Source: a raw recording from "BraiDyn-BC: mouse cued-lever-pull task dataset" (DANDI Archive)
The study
The dataset pairs wide-field calcium imaging of mouse dorsal cortex with behavioural measurements while 25 mice learn, over 15 sessions, to pull a lever for water after a tone. Rest and sensory-stimulation recordings were also made.

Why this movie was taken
It is one of many recordings, an awake resting-state session before the first training day. Nobody chose it for its content. Head-fixed male VG1-GC#61 (VGluT1-Cre::Ai162, 108 days) has GCaMP6s in excitatory neurons, imaged through the intact skull; the signal is population activity, not single cells. Olfactory bulbs at top, visual cortex at bottom, left hemisphere on the left. Left panel: blue-excited fluorescence, fixed contrast. Right panel: blue minus violet dF/F against each pixel's 25th percentile in this clip, -3.1% (black) to +25.1% (white); some blood-flow signal may remain on vessels. Nine raw frames (30 Hz) are averaged per frame, about 0.3 s each; 0 to 59.4 s of a longer recording. Spatial scale not recorded. No tones or rewards; no pulls or licks detected. Load-sensor body movement (session average 1, 2 s bins) was highest at 16-20 and 28-30 s, and low at 22-28 and 46-52 s.

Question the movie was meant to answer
How does activity across the dorsal cortex vary over time and between areas at rest, and does it relate to body movement?

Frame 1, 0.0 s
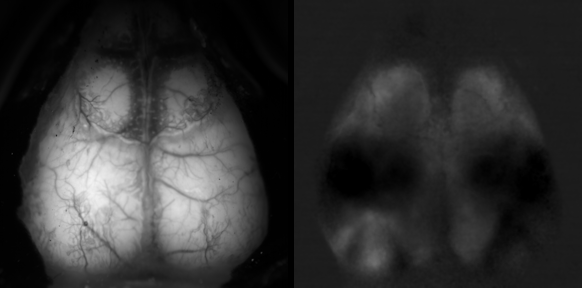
The dorsal cortex is a sheet of interconnected areas: secondary and primary motor cortex in front, somatosensory cortex across the middle and sides, retrosplenial cortex along the midline and visual areas behind. Its excitatory neurons drive one another locally, across the callosum and in loops with the thalamus, while neuromodulators linked to arousal and movement set their overall excitability. When they fire, calcium enters and GCaMP6s brightens. Each patch therefore pools many cells, probably weighted toward superficial dendrites and axons, and the slow indicator smooths fast spiking. With no task or cue, the recording tests which areas rise and fall together spontaneously, and whether those changes follow body movement.

At this moment the cortex is in a patchy, mostly low-activity state. Lateral and central somatosensory territory, probably including whisker and limb fields, lies below its own 25th percentile in both hemispheres, as expected if homotopic areas share callosal or common subcortical input. Frontal motor cortex sits modestly above baseline on both sides. Posterior cortex is less symmetric: left visual cortex holds the strongest focus, while the right shows only a weaker, more medial elevation. This could be a local spontaneous event or incidental visual input; one frame cannot separate these, nor show whether the quiet somatosensory cortex is falling or about to recover.

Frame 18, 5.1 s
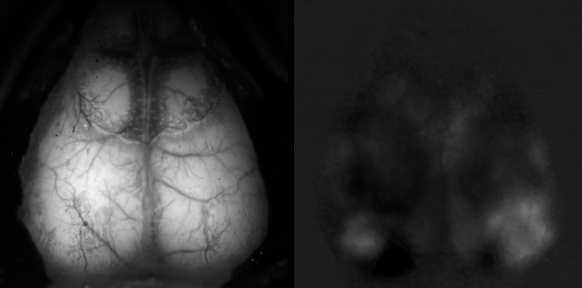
Visual cortex is now the most active region, and its two hemispheres are only loosely coupled. Activity rises in left visual cortex by 2.4 s, both sides peak together near 2.7 s at about 11% above baseline, and by 3.3 s the left has fallen below baseline while a smaller right remnant persists. At 4.5-4.8 s visual cortex drops to the bottom of the display range on both sides, most widely on the right, before paired patches return at 5.1 s, the right one larger. Frontal motor cortex instead rises and fades nearly symmetrically. Shared callosal or thalamic drive could explain the motor pairing and the common visual peak; separate inputs from each eye or local recurrent bursts could explain the visual mismatches. The visual troughs may reflect reduced firing, perhaps through inhibition, or residual blood signal.

Around 0.9 s most of the cortex brightened together and subsided by 1.8 s, probably a brief shared excitation, though the sharp midline venous signal suggests blood flow or motion contributed. Somatosensory cortex largely recovers toward baseline, the right lateral part last, so its initial low was transient. Body movement averages 1.5 times the session mean over 0-2 s but only 0.4 over 2-4 s, so a small movement may have accompanied the 0.9 s rise, while the 2.7 s visual event needed none.

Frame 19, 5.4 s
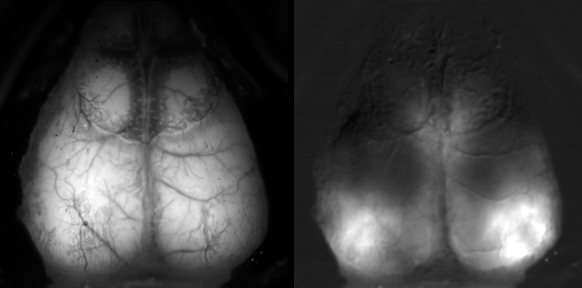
Excitatory neurons across both visual cortices are now recruited almost at once. Within about 0.3 s the right lateral focus rises to the top of the display range, and the small left patch expands into a broad, bright field. Retrosplenial cortex and medial frontal cortex rise with them, while central somatosensory cortex brightens only slightly, so this is a selective posterior-midline pattern rather than uniform excitation. In other mouse work, visual, retrosplenial and cingulate/secondary motor areas are reciprocally connected. Shared thalamic or arousal-related drive through that network is a plausible cause, but a visual input is not excluded.

The onset is too fast to be mainly blood flow. Sharp vessel edges suggest slight brain displacement, and body movement in this 2 s bin averages 1.6 times the session mean, so the mouse may have moved; the bin is too coarse to say whether movement or visual firing came first.

As at 2.7 s, a strong drive can engage both sides together, so the left-right mismatches between these peaks probably reflect local events. The left medial trough vanishes just as quickly, favouring briefly reduced firing over slow blood signal.

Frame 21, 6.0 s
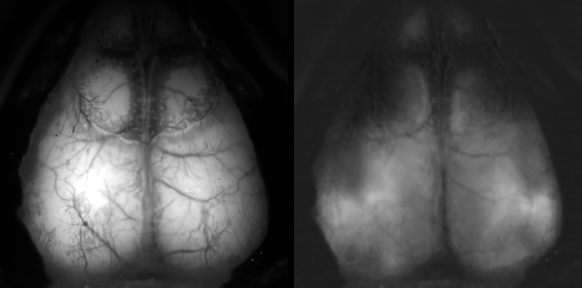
Excitatory activity is shifting from visual cortex into somatosensory and parietal cortex in both hemispheres. By 5.7 s the two visual foci have dimmed sharply, while the dark central somatosensory fields have filled in. By 6.0 s the strongest activity lies along the anterior border of visual cortex, probably in posterior parietal and neighbouring trunk or whisker cortex. Posterior visual cortex keeps fading, and left lateral somatosensory and lateral frontal cortex stay low, so recruitment is broad but not global.

The central fields rise almost together, which favours shared thalamic or arousal-related drive over a simple wave, though fast corticocortical spread could be missed at 0.3 s. Body movement is above the session average at this time, so limb, body and whisker feedback could also contribute; the sharp vessel edges of 5.4 s have softened, consistent with a brief displacement.

The visual signal halves in just under 0.5 s, about the half-decay of GCaMP6s itself in other transgenic mice (0.36-0.51 s, PMC4177405), so visual firing probably almost stopped after 5.4 s; motion may also have inflated that peak.

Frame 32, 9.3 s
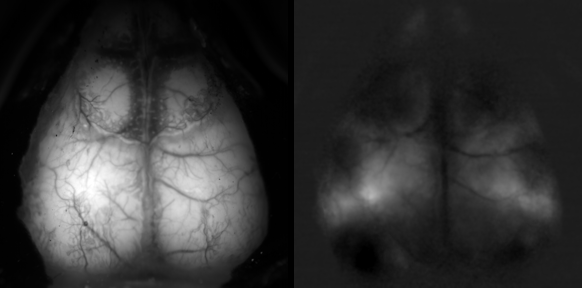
Somatosensory and parietal cortex now sustain activity in both hemispheres while visual cortex falls quiet. The band along the anterior visual border persists throughout, and central somatosensory cortex dips at 7.2 s, brightens again to about 16% above baseline by 7.8-8.1 s, then fades by 9.3 s. This rebound suggests renewed excitatory firing rather than only slow GCaMP6s decay. Body movement is well above average over 6-8 s (2.4 times the session mean) and still raised over 8-10 s (1.4), so limb, whisker or body feedback is a likely contributor; continuing thalamic or callosal drive would explain the stable bilateral pattern.

Frontal motor cortex dips, joins the 7.8 s rise, then drops near or below baseline, so it is only briefly coupled to the posterior band. Midline vessels also brighten at 7.5-7.8 s, so motion or blood signal may inflate that rise.

Left lateral visual cortex is below baseline by 6.6 s and stays low; a weaker trough follows on the right. Local inhibition or lost input could explain this. Delayed blood-volume increase after the 5.4 s surge is another possibility, though the right side, bright before that surge, shows the smaller dip.

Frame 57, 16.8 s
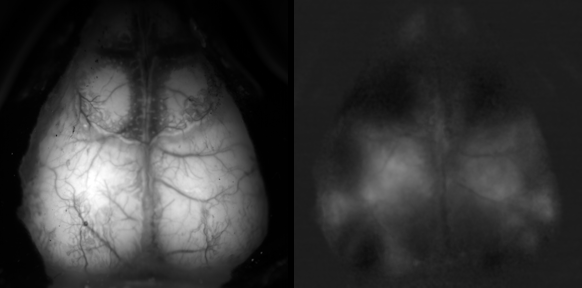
Activity alternates between frontal and somatosensory networks, with both hemispheres switching nearly together. The parietal-somatosensory band collapses by 10.5 s as body movement falls below average, and anterolateral cortex, probably orofacial, whisker and forelimb somatosensory-motor fields, falls well below baseline on both sides. Those fields recover by 12.3 s, and frontal motor cortex with an anterolateral strip peaks near 12.6 s in a nearly movement-free bin (0.3 times the session mean), then fades by 14.4 s. Central, probably limb and trunk, somatosensory cortex rises at 15.3-15.6 s, dips at 16.2 s and strengthens by 16.8 s as frontal cortex drops below baseline. Shared thalamic or callosal drive could explain the symmetry; withdrawn drive or inhibition could explain the troughs, though residual blood signal may contribute.

The somatosensory rise comes as movement climbs from 1.5 times average (14-16 s) to 3.5 (16-18 s). Limb feedback or movement-related arousal is therefore plausible, but 2 s bins cannot show which came first. The olfactory bulbs also brighten slightly, perhaps reflecting sniffing.

A small left visual focus persists from 11.7 to 15.0 s without a matching right focus, again suggesting local activity.

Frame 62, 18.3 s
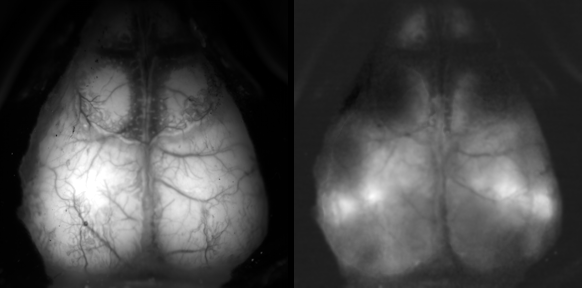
Movement-period activity is concentrating in posterior-lateral cortex and then spreading into visual cortex. Central somatosensory fields strengthen in both hemispheres to about 15% above baseline by 17.7 s and then hold. By 18.0 s paired foci stand out along the anterior visual border, probably in posterior whisker or parietal cortex, and further laterally, possibly in auditory cortex. Matching foci on both sides favour shared thalamic or callosal drive, with limb, whisker or self-generated sound feedback as possible sources. In other mice, limb sensorimotor and auditory cortex depolarise with running while barrel cortex does not (PMC5883328), which resembles this layout.

Visual cortex stays near baseline until 18.0 s, then rises broadly within 0.3 s; retrosplenial cortex is already raised from 17.1 s and steps up with it. This late, diffuse visual rise suits movement-related arousal, known to raise primary visual cortical activity in other mouse work. Medial frontal cortex joins from 17.1-17.4 s while lateral frontal cortex remains low, so recruitment is still selective.

The olfactory bulbs brighten unevenly, consistent with sniffing. Midline vessels brighten at 17.1-17.4 s, then darken abruptly, so motion or blood signal probably contaminates part of this sequence.

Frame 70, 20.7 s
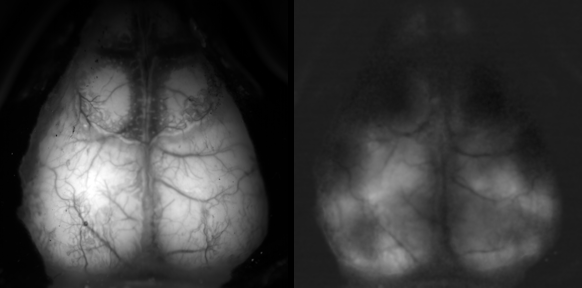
The movement-period network extends fully into visual cortex, then nearly the whole posterior cortex quiets together. Excitatory activity builds at the posterior visual margin from 18.6 s, strongest on the left, with a weaker right band reaching the lateral border by 19.2-19.5 s. Central somatosensory cortex peaks at about 19% above baseline near 18.9 s, and the earlier lateral and parietal foci stay active, so visual neurons join that pattern rather than replace it. The centre of each visual field remains dimmer, suggesting that particular retinotopic zones or higher visual areas are engaged, so the diffuse 18.3 s rise was the start of a patterned event.

From 19.8 to 20.7 s, posterior areas fade with their pattern retained, and the olfactory bulbs dim too. This fits a shared loss of drive as body movement halves, from 2.6 times average at 18-20 s to 1.3 at 20-22 s, with slow GCaMP6s decay leaving a residue. Lateral frontal cortex sinks further on both sides, probably through reduced firing, though delayed movement-related blood-volume changes could also contribute.

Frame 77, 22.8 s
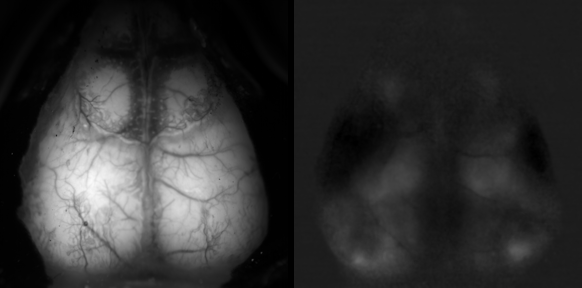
The posterior movement-period network is winding down into small remnants while anterolateral cortex switches off on both sides. Posterior activity fades until 21.3 s, central somatosensory cortex partly rebounds by 22.2 s, then most areas dim again, with retrosplenial cortex falling to about baseline. This stepwise decline suggests fluctuating drive rather than GCaMP6s decay alone, though midline vessel brightening at 21.6 s points to some motion or blood signal. The timing fits movement dropping after 22 s.

Visual activity contracts to a compact posterolateral focus in each hemisphere. This pairing suggests shared input or callosal coupling between matching visual zones.

Anterolateral, probably orofacial and forelimb, cortex falls well below baseline between 22.2 and 22.8 s, more extensively on the left. This resembles the 10.5 s trough and probably reflects withdrawn sensory or thalamic drive, or inhibition. Meanwhile frontal motor cortex recovers, dips again at 22.2 s and rises slightly above baseline by 22.8 s; such rapid reversals weaken my earlier blood-volume explanation for its trough.

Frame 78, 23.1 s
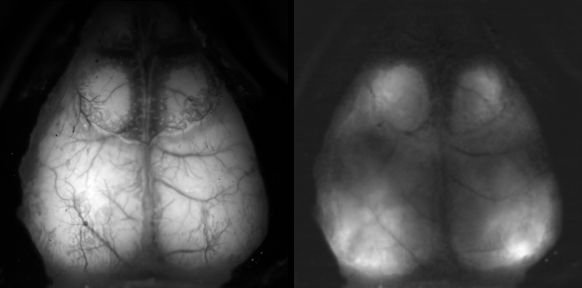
Excitatory neurons in visual and frontal motor cortex are recruited together in both hemispheres within about 0.3 s. The compact posterolateral visual foci expand into broad fields. The right field still peaks at its earlier focus, so those remnants may have marked zones already primed to fire, while the left is engaged more evenly. Central somatosensory cortex hardly changes and retrosplenial cortex rises only modestly, so this is a selective front-and-back pattern, unlike the 5.4 s surge with its stronger midline component.

Anterolateral cortex recovers sharply from its trough, leaving only a weak low on the left. That speed favours returning excitatory drive over slow blood-volume change.

The surge falls within the low-movement bins (22-28 s), so large body movement is an unlikely cause. An arousal shift, eye or whisker movement the load sensor would miss, or coupling between frontal and visual areas, known from other mouse work, remains possible.

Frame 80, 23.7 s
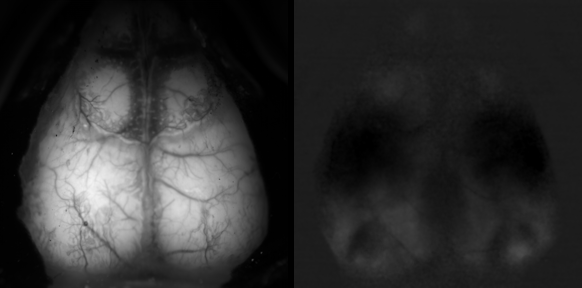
Excitatory activity collapses across visual and frontal motor cortex, and anterolateral sensorimotor cortex returns to a deep bilateral trough. The visual and motor fields have already dimmed by 23.4 s and are near baseline by 23.7 s, while the anterolateral lows reappear on both sides and then deepen to the bottom of the display range. Such symmetry fits lost thalamic or callosal drive, perhaps with inhibition.

Nearly every area falls together, to about a tenth of its peak within 0.6 s, faster than the GCaMP6s half-decay of 0.36-0.51 s measured in other transgenic mice (PMC4177405) would readily allow, and the sharp vessel outlines also fade. A brief cortex-wide component, from shared excitation, motion or blood signal, was therefore probably added to the 23.1 s pattern. The anterolateral recovery I attributed to returning drive may have been this component masking a continuing trough.

The compact right posterolateral visual focus outlasts the surge weakly, while the centre of each visual field falls slightly below baseline inside a weakly active surround. Local visual zones thus still differ, more clearly within each hemisphere than between them. These rapid changes occur in low-movement bins, so large body movement is not required.

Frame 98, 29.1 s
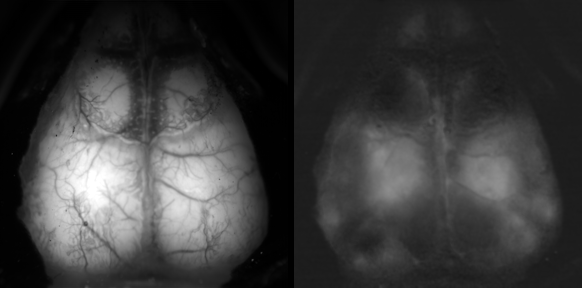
Excitatory activity passes through a near-silent state and two quiet-state patterns before the limb and trunk somatosensory fields switch on with renewed movement. At 24.0 s visual and anterolateral cortex both lie far below baseline in each hemisphere. By 24.6 s retrosplenial, medial frontal and frontal motor cortex are active on both sides while anterolateral cortex stays deeply low. In other mouse work, midline and lateral sensorimotor networks often oppose each other at rest. The trough largely fills by 25.5 s as midline activity fades, so its recovery needs no large body movement. Both visual cortices then peak near 26.4 s, more strongly on the right, and wane as frontal cortex sinks below baseline. Central somatosensory cortex stays within about 2% of baseline throughout these low-movement bins (0.2 times the session mean).

Between 28.5 and 29.1 s, central somatosensory cortex rises steeply and symmetrically to about 11%, with weaker posterolateral foci and brighter olfactory bulbs. This falls in the 28-30 s bin, the highest of the clip (3.8), and resembles the 16-18 s pattern, strengthening the link to limb feedback or movement-related arousal, though the order within the bin is unknown. Frontal cortex stays low again. A sharp midline venous brightening at 28.8 s points to motion or blood signal, but the broad, area-specific fields are probably largely neuronal.

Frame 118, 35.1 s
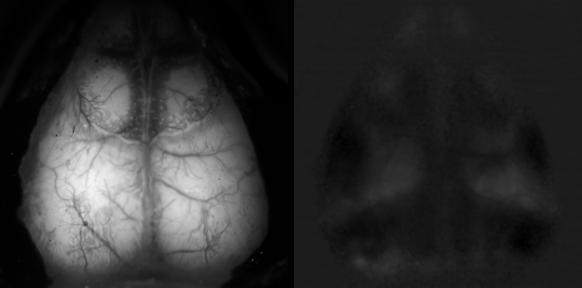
Excitatory activity repeats the earlier movement-period sequence, passing from somatosensory to visual cortex before subsiding. Central limb and trunk fields peak on both sides near 30.3 s at about 20% above baseline, as the highest-movement bin ends. By 30.9-31.2 s they have dimmed while parietal and left posterior visual cortex peak; right visual cortex rises only to about 5%. A similar order at 16-20 s, again strongest at the left posterior visual margin, suggests a recurring drive, perhaps limb feedback followed by arousal-related or visual input. Midline vessels again brighten and then darken, so motion or blood signal probably contributes.

The decline is uneven: central somatosensory cortex falls to about 4% at 33.0 s, rebounds symmetrically to about 9% by 33.9-34.2 s, and collapses by 35.1 s. Body movement stays above average over 30-36 s (1.8, 1.4 and 1.7 times the session mean), so the rebound probably reflects renewed firing with further, smaller movements.

Anterolateral cortex returns to its bilateral trough. Lateral visual cortex also sinks, more deeply on the right although the left surged harder, so delayed blood-volume change alone is a poor explanation; local inhibition or lost input is plausible.

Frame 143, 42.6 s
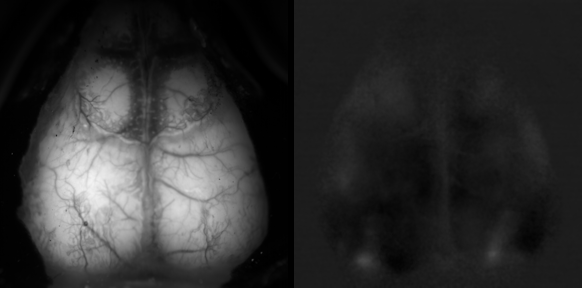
Excitatory activity swings from the limb and trunk somatosensory fields to a frontal-visual pattern, then narrows to small visual foci. At 36.0-36.3 s both central fields surge to about 10% above baseline with posterolateral foci and brighter olfactory bulbs, as in the movement periods, while lateral visual cortex stays deeply low, especially on the right. Body movement is moderately raised here (1.7 times average at 34-36 s, 1.1 at 36-38 s), so limb feedback is plausible; the midline vessels brighten too, so motion or blood signal may inflate the rise. The surge has largely collapsed by 37.5 s with visual cortex still quiet, so the somatosensory-to-visual sequence I called recurring is not obligatory.

By 39.0 s, with movement at 0.2 times average, frontal motor and lateral visual cortex are active on both sides, repeating the 23.1 s pairing and supporting a recurring coupled state of low movement. A brief, symmetric central somatosensory rise at 40.5-40.8 s, in a bin of average movement, interrupts it. The visual hemispheres separate: the right dominates at 40.2 s, a compact left posterior focus at 41.4 s, and weak foci remain in both at 42.6 s. Local recurrent activity or differing eye input could explain this alternation. Frontal motor cortex dips symmetrically at 41.4 s and recovers by 42.6 s as central somatosensory cortex falls, again suggesting opposed networks.

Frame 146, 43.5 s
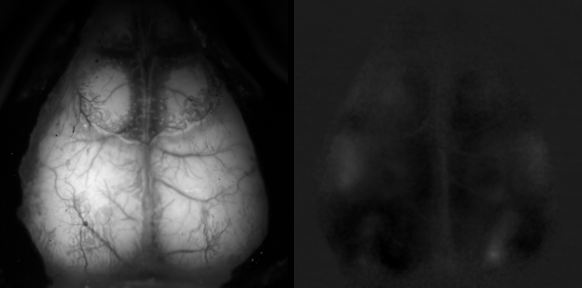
Excitatory activity appears weakly in lateral somatosensory cortex on both sides, probably the whisker fields or secondary somatosensory cortex, while frontal motor cortex and the left visual focus fade. Both lateral fields are about 2% above baseline by 42.9 s. The right then holds, while the left builds slowly into the stronger, compact patch, near 3%, by 43.5 s. This pairing suggests shared thalamic input or callosal coupling, while the unequal growth leaves room for local amplification. Body movement is low in this bin (0.2 times the session mean), so whisking or facial movement, which the load sensor could miss, is a plausible source. Central limb and trunk cortex stays low, so this differs from the earlier movement-period pattern.

The left posterior visual focus is nearly gone by 43.2 s, while its right counterpart persists, so their pairing at 42.6 s did not reflect tight coupling. Lateral visual cortex remains below baseline around these zones. Frontal motor cortex weakens, falling below baseline on the right, which fits the frontal-somatosensory opposition only loosely.

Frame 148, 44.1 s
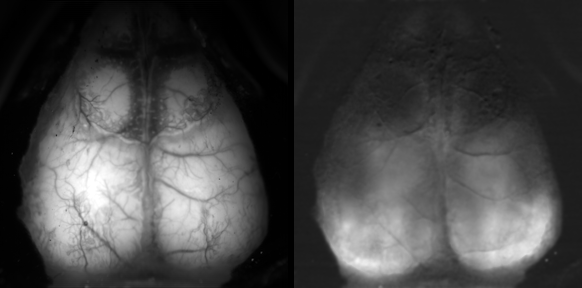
Excitatory neurons across both visual cortices switch from quiet to strongly active within about 0.6 s, while frontal motor cortex stays near baseline. At 43.8 s the posterior cortex rises only weakly and diffusely, filling the lateral visual troughs. By 44.1 s activity is strongest along the posterior and lateral visual margins, at 15-20% above baseline, resembling the movement-period patterns near 19 and 31 s. Central limb and trunk cortex and retrosplenial cortex join at the same time but at about half that strength, so somatosensory cortex does not lead here as it did then. The lateral somatosensory patches no longer stand out.

The midline sinus and its branches flash at 43.8 s and stand out less against the bright cortex by 44.1 s. Movement climbs from 0.2 times average (42-44 s) to 2.0 (44-46 s), so this is probably the onset of another body movement, which could shift the brain or venous blood and bring arousal-related visual drive; a visual input is not excluded, and the 2 s bins cannot order these events. Motion may add to the rise, but the area-specific pattern favours a largely neuronal surge. The right posterior focus persists until it merges with this wider recruitment.

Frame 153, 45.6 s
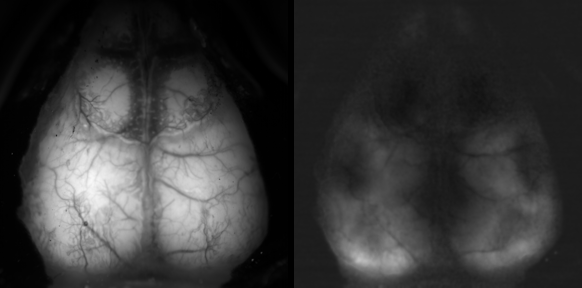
Excitatory activity in visual cortex peaks on both sides, and the movement-type network then loses its drive. The posterior and lateral visual margins are brightest at about 44.4-44.7 s. Central limb and trunk somatosensory cortex strengthens alongside them, more on the right, and remains raised to about 45.0 s, so somatosensory cortex can accompany or outlast a visual surge as well as precede one. The olfactory bulbs brighten by 44.7 s, perhaps with sniffing, and body movement over 44-46 s averages twice the session mean, which supports movement feedback or movement-related arousal as a source.

Retrosplenial cortex disengages first, falling from 44.4 s to about baseline by 45.6 s while visual cortex is still active. This points to area-specific withdrawal rather than one common fade. From 45.3 s the remaining fields dim with their pattern retained, probably reduced firing plus slow GCaMP6s decay, and the posterior visual margins persist longest. Frontal motor cortex sinks slightly below baseline on both sides and left lateral somatosensory cortex stays low, through lost drive or inhibition. The quieting just precedes the low-movement bins at 46-52 s.

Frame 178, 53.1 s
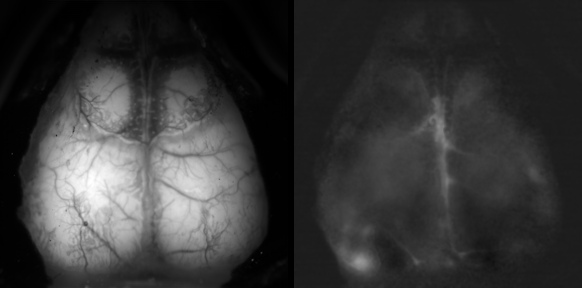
Excitatory activity moves from visual to frontal-anterolateral cortex, then falls nearly silent before small visual foci return. By 46.8 s left visual and lateral somatosensory cortex are in deep troughs while right visual cortex stays active, so the shared visual surge ends unevenly. By 48.0 s frontal motor cortex and an anterolateral strip, probably orofacial or forelimb sensorimotor cortex, are strongly active on both sides, peak near 48.6 s and remain so at 49.2 s, while central limb and trunk cortex stays at or below baseline; right lateral visual cortex is active with them until 48.9 s. Body movement is only 0.2-0.3 times average from 46 to 52 s, so large movement is unlikely; facial movement or internally generated motor-network activity, through shared thalamic or callosal drive, is plausible.

This pairing, seen weakly at 12.6 s, shows that the frontal-anterolateral opposition at 24.6 s is not fixed. By 50.7 s both have largely collapsed, and anterolateral cortex is again low by 51.9 s.

Paired posterolateral visual foci then appear; the left strengthens by 53.1 s as the right disappears, suggesting local amplification. Central somatosensory cortex brightens diffusely at 53.1 s as movement rises above average (1.4 times over 52-54 s), but the sharply bright midline sinus suggests that motion or venous blood contributes, as at 43.8 s.

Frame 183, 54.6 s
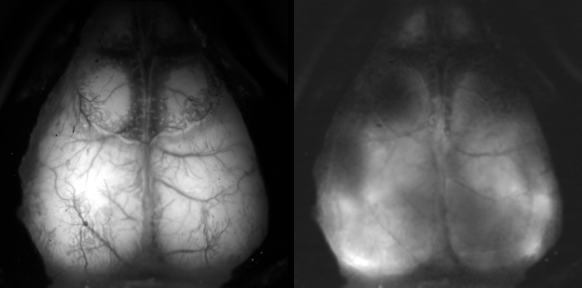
Excitatory activity replays the movement-type sequence, limb and trunk somatosensory cortex first and visual cortex about a second later. Both central fields switch on together by 53.4 s and reach about 14% above baseline by 54.6 s, so the diffuse rise at 53.1 s was probably their neuronal onset rather than mainly motion or blood. Posterolateral foci, perhaps whisker or auditory cortex, then strengthen on both sides. Visual cortex rises weakly on the left at 54.3 s and broadly by 54.6 s, while the right is active mainly along its lateral margin.

The left posterior visual focus persists throughout and lies within the brightest part of the surge, perhaps marking an already excitable zone. The olfactory bulbs brighten too, and the midline sinus flickers. Body movement rises from 1.4 times average (52-54 s) to 2.3 (54-56 s), so limb feedback, sniffing and later arousal-related visual drive together fit this sequence. Frontal motor cortex and left lateral somatosensory cortex stay near baseline, so the recruitment remains selective.

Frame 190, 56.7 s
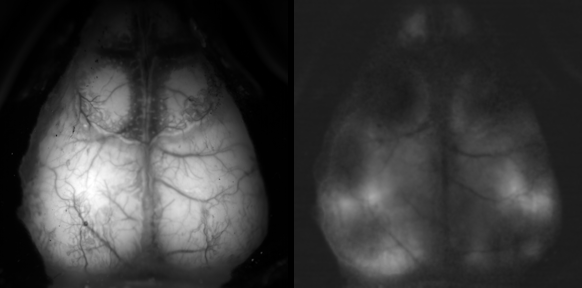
Excitatory activity in visual cortex peaks with a strong left bias and then collapses, leaving smaller zones still driven in both hemispheres. By 54.9 s the left visual field, including its centre, is bright almost throughout, whereas the right stays active mainly along its lateral margin. Left dominance, as near 19 and 31 s, suggests stronger local amplification or different eye input on top of a shared drive.

Between 55.2 and 55.8 s most of the left field dims sharply. By 56.4 s its centre has about half the signal of its posterior margin, though still above baseline, so firing probably falls there first, perhaps through inhibition.

The paired foci along the anterior visual border and further laterally, probably whisker or parietal and auditory cortex, hold through 56.4 s before weakening. They resemble the 18.0 s foci but here outlast the visual surge, which favours continuing thalamic or callosal drive over GCaMP6s decay alone. Central limb and trunk cortex dips at 55.5 s, rebounds to about 10% by 55.8-56.1 s and then fades. Body movement remains above average (2.3 times over 54-56 s, 1.7 over 56-58 s), so limb and whisker feedback or self-generated sound could sustain these fields; the left olfactory bulb also stays bright, consistent with sniffing.

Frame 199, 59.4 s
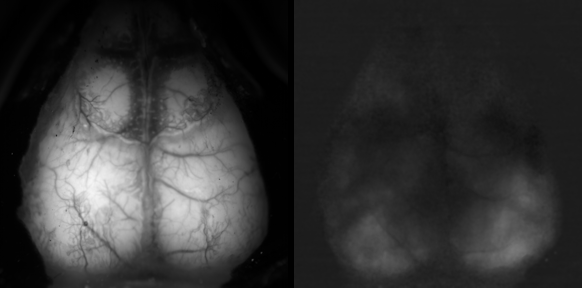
Excitatory activity renews in both somatosensory and visual cortex, shifts toward right visual cortex, then contracts to two visual fields. After a brief dip at 57.0 s, the central limb and trunk fields and posterior visual margins rise together by 57.6 s, so this time somatosensory cortex does not clearly lead. The changing midline contrast suggests that motion or blood signal adds to this step.

By 57.9-58.2 s right visual cortex outshines the left, reversing the 54.9 s bias. Alternating local excitability or differing eye input fits better than a fixed left advantage. The paired parietal and lateral foci fade as the olfactory bulbs dim, consistent with waning whisker or sniffing-related drive.

Central somatosensory activity declines from 57.9 s and is near baseline on both sides by 59.4 s, as movement drops from 1.7 to 0.7 times average; retrosplenial and right anterolateral cortex are low too. The centre of the left visual field stays above baseline but dimmer than its surround, and the difference narrows by 59.4 s as surround activity falls and the centre recovers a little.

Across the clip, limb and trunk activity follows movement closely: it averages 7.5% above baseline in bins at or above the session mean and 0.4% in bins below half of it. Visual and frontal activity follow movement weakly or not at all.

